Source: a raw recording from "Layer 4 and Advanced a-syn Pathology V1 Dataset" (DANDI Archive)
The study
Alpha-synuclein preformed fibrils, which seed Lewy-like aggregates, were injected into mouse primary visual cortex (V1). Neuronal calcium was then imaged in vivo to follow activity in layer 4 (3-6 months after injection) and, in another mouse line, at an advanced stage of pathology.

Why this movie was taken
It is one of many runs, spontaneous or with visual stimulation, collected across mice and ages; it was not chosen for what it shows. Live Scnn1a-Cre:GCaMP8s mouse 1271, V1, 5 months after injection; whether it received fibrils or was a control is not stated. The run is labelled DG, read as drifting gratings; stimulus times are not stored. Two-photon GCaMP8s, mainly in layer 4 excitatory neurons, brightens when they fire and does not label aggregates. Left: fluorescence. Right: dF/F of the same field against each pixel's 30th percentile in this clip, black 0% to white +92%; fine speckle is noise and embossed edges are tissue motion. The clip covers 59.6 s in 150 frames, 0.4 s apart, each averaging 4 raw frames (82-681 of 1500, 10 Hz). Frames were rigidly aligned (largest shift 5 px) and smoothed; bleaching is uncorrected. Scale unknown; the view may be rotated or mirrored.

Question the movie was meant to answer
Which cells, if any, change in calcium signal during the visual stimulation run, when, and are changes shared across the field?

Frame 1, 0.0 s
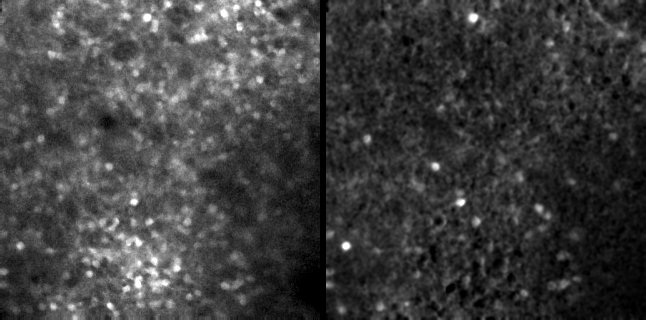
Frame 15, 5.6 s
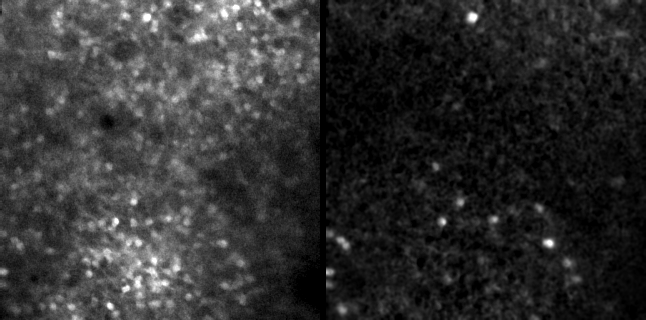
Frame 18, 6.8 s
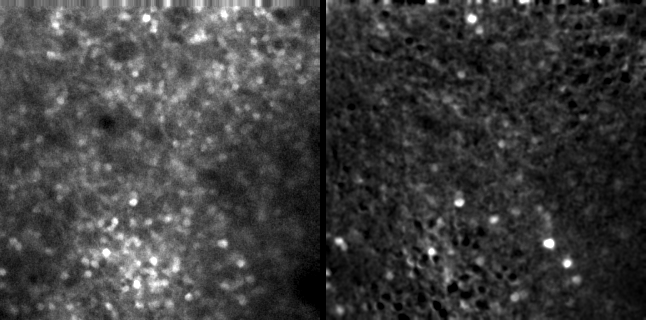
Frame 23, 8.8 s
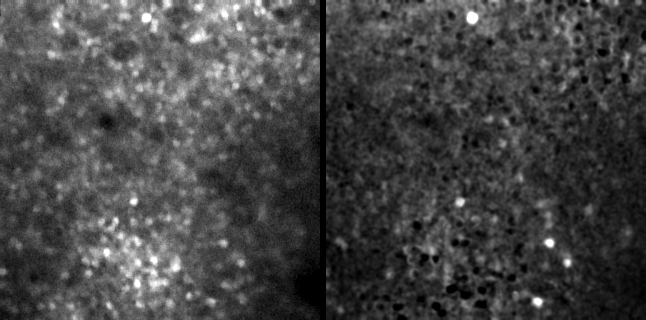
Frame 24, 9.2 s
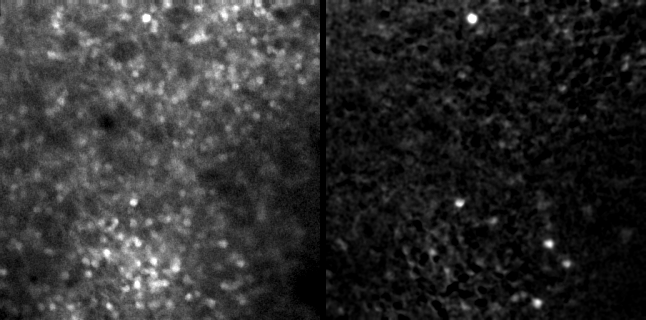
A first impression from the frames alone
The same three layer 4 neurons appear to form one local group twice, about 25 s apart. Seen: the upper-left soma and both cells of the pair are raised together at 1.6-4.8 s, and somata at the same three positions are raised together at 27.2-27.6 s. The upper-left soma was treated in the notes as newly recruited at 27.6 s, but its position matches the mid-field cell that was bright at 0.0-3.2 s. It is also faint at 23.6 s, when the pair is active. Inference: this may be a recurring ensemble, either recalled by a repeated stimulus feature or reactivated by local recurrent coupling. Known: layer 4 excitatory cells are recurrently connected, and spontaneous and evoked ensembles recur in mouse V1. A return of the same focal plane could also bring back the same cells.

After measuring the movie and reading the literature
Three neurons brighten together twice, probably by chance
In one minute of recording from a mouse's visual cortex, the same three nerve cells were bright together twice about 25 seconds apart, but such repeats among neighbouring cells were no more common than expected by chance (1 of 774 trios), so this is not good evidence for a special local team.

Untestable first: there is no stimulus log, no behaviour, and the cells could not be found in another run. The test the claim most needs came out against it: among trios within 55 px, 1 of 774 recurs at least 10 s apart, against 0.5 expected when traces are shifted by whole 4 s cycles (p = 0.36).

What is seen is sound. Three layer 4 somata, A and a touching vertical pair, brighten above their surroundings at 1.6-4.8 s and 27.2-28.4 s, at the same positions within about a pixel. A is the early mid-field cell, as the reader said. But the traces differ. A and the lower cell are already bright when the clip opens, and the lower stays high until about 12 s. Later the upper cell rises at 26.4 s, A peaks at 27.6 s, and the lower reaches only about 0.3. At 23.2 s the upper fires strongly with the lower silent. At 6 SD the late event disappears.

Are they a group? Overlap of the two active sets is 4 cells against 3.75 expected among active cells, and the fourth lies over 50 px away. Distant trios recur more than shifts predict (18 of 3000, p = 0.007), though not once slow baseline is removed (4 of 3000, p = 0.20). The field also pulses every 4.00 s in both grating runs of this mouse and not mainly in its spontaneous run. I infer the grating cycle; three other mice do not show it as their top period.

Against my reading: joint frames after 8 s are 6 against 1.1 (p = 0.04); A-upper residual correlation is 0.62, and A-lower, 0.11 over the clip, is 0.36 after 8 s, beyond 110 of 110 shifts; early trios recur 4 of 816 against 0.42 (p = 0.032). These are nominal tests of a trio chosen by eye, and 709 of 14190 trios are at least as correlated after 8 s.

Best explanation (60%, inferred): active neurons under field-wide fluctuation overlap partly by chance, with a related A-upper pair. Shared tuning (20%), local coupling (8%) and arousal (7%) remain possible; mechanism is untested. Nothing can be said about fibrils.

The nearest paper opened, PMC8376248, already shows recurring V1 layer 2/3 ensembles with shuffle controls. Only the layer would be new, and two events in one excerpt do not establish it.

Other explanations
1. Shared tuning, the trio recalled by a repeated grating (about 20%). For: 4 s power in all three; residual A-upper correlation. Against: upper-cell onsets fall at 1.6 and 26.4 s, 1.6 and 2.4 s into the 4 s cycle, and the lower cell's plateau spans three cycles. Untested: orientation order is unknown.
2. Local recurrent ensemble (about 8%). For: the nominal trio tests in checks. Against: local trios do not recur above chance (1 of 774), partners of A and the upper cell are scattered, solo firing.
3. Arousal or locomotion shared across the field (about 7%). Could give the residual and distant correlations; behaviour not recorded, untested.
4. Axial motion or focus return (under 5%). Neighbours are mostly flat and the three traces relate differently to sharpness; upper cell's -0.35 with image similarity is the one sign for it.
Contributors rather than full rivals: bleed between the touching pair does not explain the lower cell's 0.3 at 27.2 s, because it was 0.06 when the upper was 0.73. Slow decline (median field brightness falls by roughly a quarter) inflates full-clip correlation and the a check shuffle.
A fibril effect cannot be tested: injection status is not given.

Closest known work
Nearest: PMC8376248 (opened, passages): ensembles of V1 layer 2/3 cells recur in spontaneous and grating-evoked activity, over up to 46 days, against shuffles. Same: recurring co-active V1 cells in two-photon calcium. Differs: layer 2/3, many repeats, unbiased detection, no fibrils. Left as new here: at most a layer 4 example, and it did not pass the local-trio test.
PMC5955581 (opened, passages): layer 2/3 V1 triplet motifs after removing stimulus and population activity; statistical motifs, not one trio twice.
PMC5519560 (opened, passages): gratings drive layer 2/3 neuropil more reliably than somata; neuropil co-fluctuates to at least 200 um.
PMC8643497 (opened, passages): striatal fibrils, layer 2/3 somatosensory cortex; pairwise correlation raised during whisking only.
PMC6971207 (opened, passages): Scnn1a layer 4 V1 responses to gratings; no ensemble analysis in the passages read.
PMC10774145 (not opened, abstract): ensemble photoactivation excites close, similarly tuned cells.

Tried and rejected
Different cells in the two epochs: rejected. Motion or focus as the common cause: unlikely. Bleed alone: rejected. Full-clip circular shuffle (p about 0.0003): set aside, because the early plateau and decline inflate it. Unconstrained 30-shift trio counts showed observed values outside the shifted range in the main movie (4 against 0-3) and the spontaneous run (60 against 14-57), which my first draft wrongly called within range; replaced by clock-preserving shifts with 40-150 repeats. Matching the field in the same mouse's other movies: failed.
Could processing have made it? Rigid alignment, 4-frame averaging and smoothing cannot make three separate cells brighten. Averaging to 0.4 s hides sub-0.4 s order, smoothing mixes the touching pair slightly, saturation clips the lower cell early, the per-clip 30th-percentile baseline with uncorrected decline favours early "active" frames, and the 60 s excerpt of a 150 s run starts mid-activity and allows only two events. Two-epoch recurrence is therefore partly a product of the excerpt.

